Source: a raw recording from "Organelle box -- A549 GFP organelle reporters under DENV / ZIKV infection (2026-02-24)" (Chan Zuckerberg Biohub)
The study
Live human lung adenocarcinoma A549 cells, each well carrying one GFP-tagged organelle marker, were imaged in 3D every 6 h on a spinning-disk confocal: two uninfected wells, one dengue-infected and one Zika-infected. Filming began a few hours after virus was added to the infected wells; the dose is not given.

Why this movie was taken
It is one field of uninfected control well A3, part of a collection made to compare organelles with and without infection; it was not chosen for any event. Left: GFP-tagged VPS35, a marker for retromer/endosomes, as a maximum projection that may not span the cells' whole depth (gamma 0.7, fixed contrast, brightest parts can saturate). Right: label-free phase of the same field, one plane, reconstructed from brightfield. The machine-predicted nucleus and membrane channels are not shown. 0.352 µm per pixel. Only 4 frames, at 0, 6, 12 and 18 h after the first, so cells can move, divide or detach unseen between them. Bleaching, drift and focus are not corrected. Fields of one well may overlap and are not independent replicates.

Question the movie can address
Without virus, how do the VPS35 signal and the cells' number, shape and arrangement compare across the four time points, if they differ at all?

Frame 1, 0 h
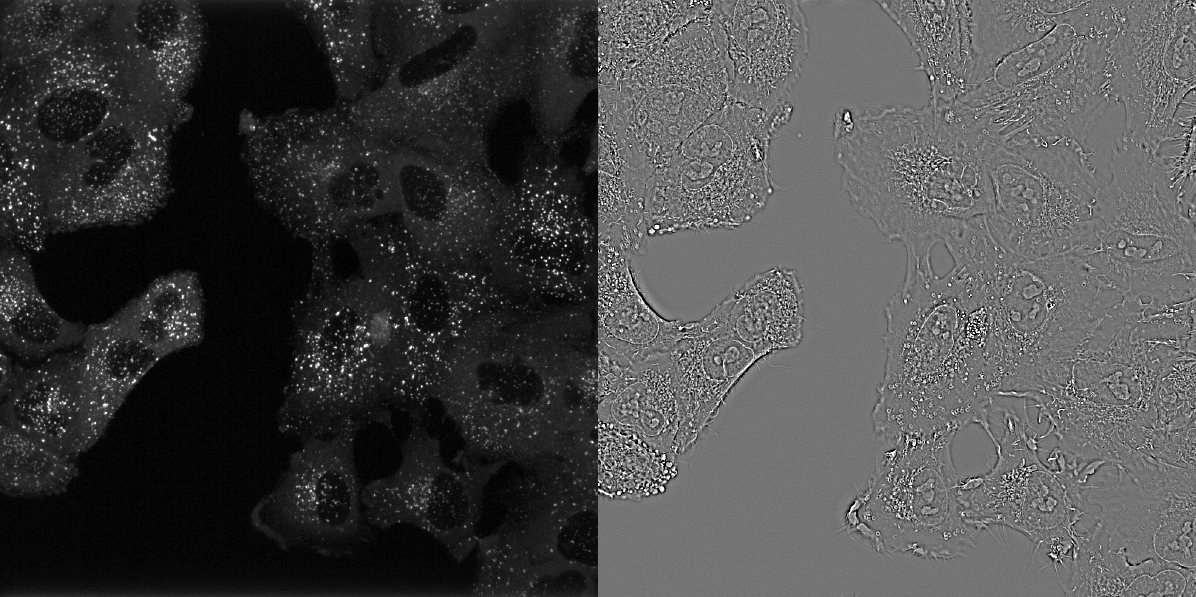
These A549 cells, an epithelial line from a human lung adenocarcinoma, are maintaining their endosomal sorting system without virus. VPS35 is the scaffold of retromer, which VPS26 and VPS29 complete. From other work, retromer is recruited to endosomes by Rab7 and sorting nexin 3 (PMC6031384), and helps pull receptors and transporters into tubules bound for the Golgi or plasma membrane, sparing them from lysosomal degradation.

Both pools appear to be present here: tagged VPS35 marks many separate cytoplasmic puncta, probably endosomes or small clusters of them, over a diffuse haze that is probably unbound protein. Nuclei largely exclude it. Puncta crowd beside the nucleus in several cells, as expected where microtubules gather endosomes, but scatter widely in others. Their number and brightness vary between neighbours, which could reflect tag expression, endosome load or cell thickness.

Most cells are spread and attached, with clear nuclei and nucleoli in phase. They form two cohesive groups facing a cell-free gap, and some border cells extend thin, ruffled margins into it, suggesting motility that one frame cannot prove. One cell at the lower border of the left-hand group is instead domed, its free rim crowded with small refractile blebs, yet it keeps VPS35 puncta. Respreading after division, cortical contraction or early death could each explain it, and no opposing cell touches that rim. The next 18 h will show how far endosomes and cell arrangement vary without infection, the baseline for the dengue and Zika wells.

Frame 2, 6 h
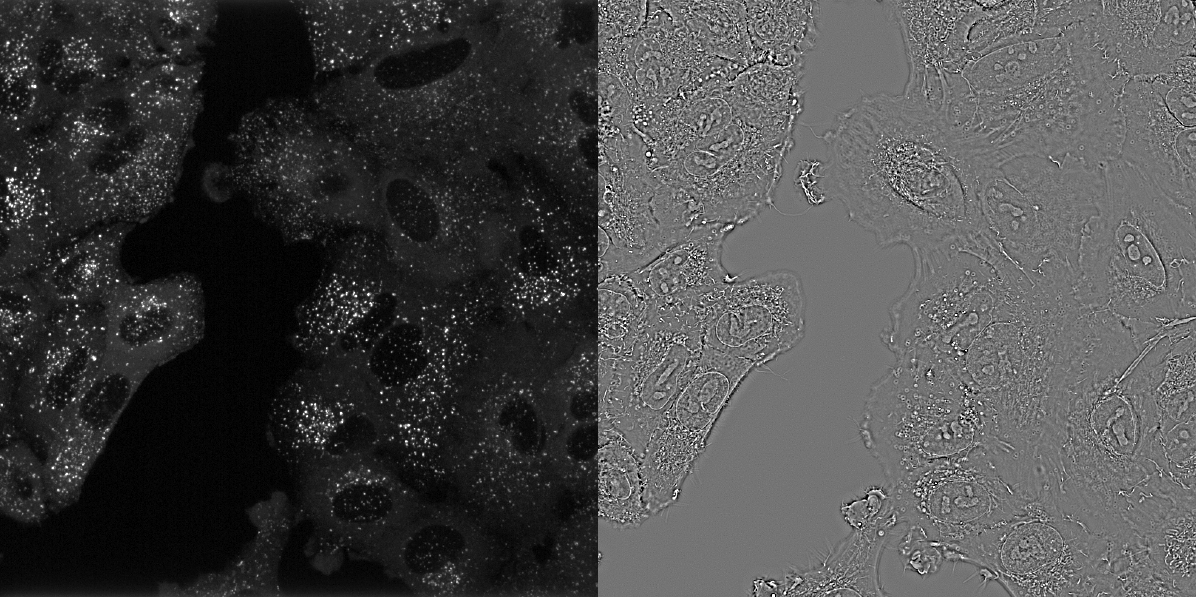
Without virus, the cells keep rearranging as a cohesive, motile sheet while retromer stays on endosomes. The two left-hand clusters, separated by a deep inlet at 0 h, now touch along much of their length, a cell with its nucleus filling part of that inlet, and several holes among the right-hand cells have closed. Spreading and crawling, driven by actin protrusion and new cell contacts, probably explain this, though unseen divisions could contribute. Another cell has entered the gap from beyond the lower border of the field, tipped by a ruffle. Cell-free ground falls from about a third of the field to under a quarter.

The central gap stays open, so the fronts have not merged, but they have begun to reach each other. The crescent-shaped ruffled body in the gap is the tip of a narrow lobe of a right-hand border cell: VPS35 haze and puncta continue from the cell into it. Fine strands in phase span from the right-hand cells to the left-hand edge here.

VPS35 remains punctate over haze, with no field-wide loss or coalescence, but its arrangement shifts locally. The cell leading the left-hand finger, if it is the same one, had many puncta toward its free edge and now has them mostly around and over the nucleus; projection can place endosomes over a nucleus. Two right-hand border cells hold dense clusters. Microtubule transport could redistribute endosomes this way, well within 6 h, so clustering alone would not signal infection. Where the blebbing cell sat at 0 h, a smoother cell with a visible nucleus now lies; if it is the same cell, the blebbing was reversible.

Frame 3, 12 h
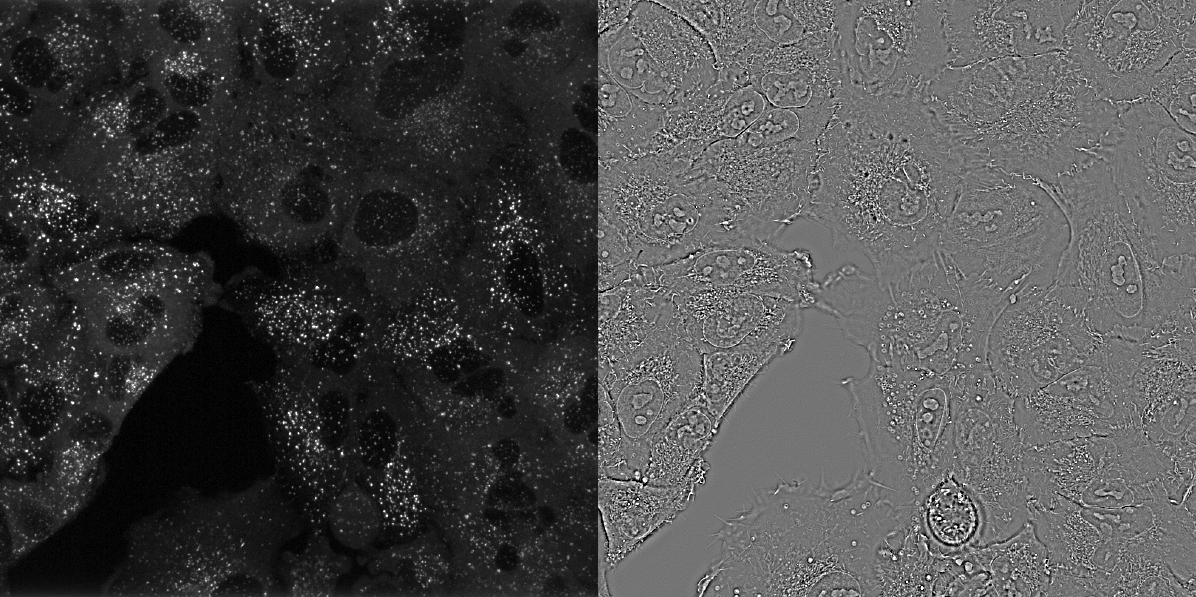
The two cell groups are closing the gap between them and have joined along its upper part, leaving a small pocket and a larger wedge below; cell-free ground has halved again, to about a tenth of the field. Opposing borders now touch, and thin lamellae from the left-hand finger and a right-hand border cell meet across the narrowest point. The join includes the place where the ruffled lobe reached across at 6 h, with only a tiny slit left there, so that protrusion probably helped start the contact. A broad, thin cell with a spiky margin occupies the lower opening, probably the one that was entering from outside the field at 6 h. Crawling and spreading, probably driven by Rac- and Arp2/3-dependent actin, best explain this. Proliferation may add cells, but no division was captured: two closely paired nuclei in the left-hand group could be daughters, though a similar pair already lay near there at 6 h.

A round, refractile cell has appeared behind the right-hand front. Its VPS35 is mostly a haze with faint puncta, and the haze shows no dark nuclear shadow. That fits mitotic rounding, when the nuclear envelope no longer excludes cytosolic protein, but a thick cell could mask its nucleus in projection, and without visible chromosomes a detaching or dying cell remains possible.

Elsewhere retromer stays punctate. Several cells hold dense clusters beside their nuclei while newly joined neighbours keep dispersed puncta, so merging has not imposed one endosome arrangement.

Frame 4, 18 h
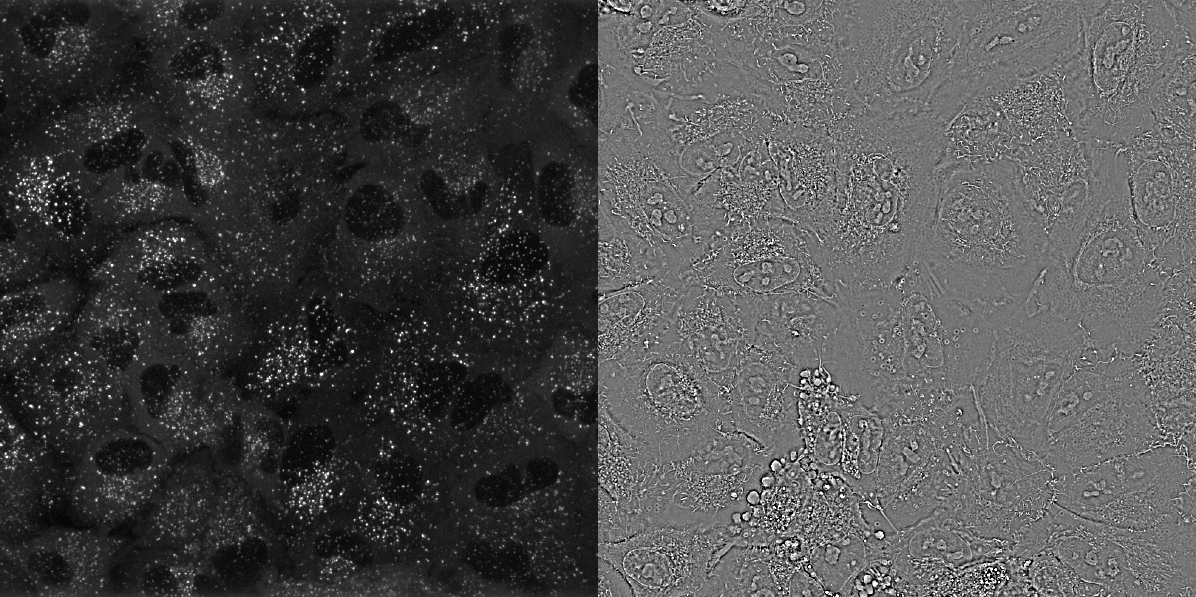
The cells have closed the gap: the two groups now form one nearly confluent sheet, with VPS35 haze and puncta filling the former wedge, narrow dim seams between cells, and under 1% of the field still empty. Cells from the left-hand front probably spread and crawled most of the way. The cells filling the wedge carry nearly as strong a VPS35 haze as the left-hand front did at 12 h, while the right-hand front and the broad lower cell were clearly dimmer, though haze also varies with cell thickness. Division may have contributed, but none was captured.

In and below the former wedge, at least two cells bear refractile blebs along their margins. The largest, with fine, dim puncta, may be the broad, thin cell seen there earlier, now contracted. More blebs show at the lower border of the field, so they are not confined to the seam. Blebbing suggests cortical contraction, respreading after division or early death; these cells still hold punctate VPS35, and a blebbing cell was already present at 0 h at a border with no opposing front. The round cell is no longer distinguishable; it could have divided and respread, moved or detached.

Elsewhere, retromer still marks separate endosomes, clustered beside some nuclei and scattered in other cells. In this field, the uninfected baseline is therefore stable punctate VPS35 despite extensive cell rearrangement, with occasional blebbing even without virus.

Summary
VPS35 is the scaffold of retromer, which in other work is recruited to endosomes by Rab7 and sorting nexin 3 (PMC6031384) and retrieves receptors and transporters from degradation. In these uninfected A549 cells it stayed on separate puncta, over a haze that is probably unbound protein, for all 18 h. Meanwhile the cells changed from two groups around a gap into a nearly confluent sheet.

At 0 h a deep inlet split the left-hand group, holes remained among the right-hand cells, and one border cell was blebbing. By 6 h the inlet had shrunk, several holes had closed, a ruffled lobe of a right-hand cell reached across the gap, and another cell was entering from outside the field. By 12 h the groups had joined above, thin lamellae met across the narrowest point, and a round cell had appeared. By 18 h the wedge was occupied, with blebbing cells in and below it. Spreading and crawling, probably actin-driven, with entry from outside the field and perhaps unseen division, would explain this. Endosomes shifted between clustered and scattered arrangements without a common trend.

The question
The movie answers partly. All four frames show punctate VPS35 largely excluded from nuclei, with marked variation between neighbouring cells and no field-wide loss or collapse. Over cell-covered ground, the density of detected puncta stays at 64 to 69 per 1000 µm² and mean signal varies by about 5%. Smaller changes, or ones offset by bleaching or focus, cannot be judged. Cell arrangement clearly changed: cell-free ground falls from about 33% of the field to 23%, 11% and under 1%. Nuclei rise from about 24 to about 40 by eye count, but division and immigration cannot be separated. Shapes range from spread to rounded (12 h) and blebbing (0 and 18 h). One field cannot define the well's baseline or show an infection effect.

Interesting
1. Several right-hand border cells hold VPS35 clusters on the gap-facing side of their nuclei at 0, 6 and 12 h. Endosomes may follow a centrosome oriented toward the free edge, as in some wound-edge cells. Confidence is low: other border cells cluster elsewhere, no build-up appears as the gap closes, and at least one such cluster remains after closure. Test with centrosome and Golgi labels, frequent imaging and microtubule disruption.

2. The left-hand finger's tip hardly advanced from 0 to 12 h, and its lower flank stayed straight, while opposing cells bore ruffled margins. Then the wedge filled within 6 h, mostly by cells whose VPS35 haze resembles that of the left-hand front. A tensioned actomyosin cable could restrain that edge until released. The shape is clear, the cell origin probable, the mechanism a guess. Test with actin and myosin reporters, laser cutting and minute-scale tracking.

3. Blebbing cells lie where the fronts met at 18 h, but contact is not needed: one blebbed at a free border at 0 h, and other uninfected fields show blebbing cells at free edges, some apparently respreading later. Respreading after division, contraction or early death is possible. Test with caspase and membrane-integrity dyes and minute-scale tracking from mitosis.

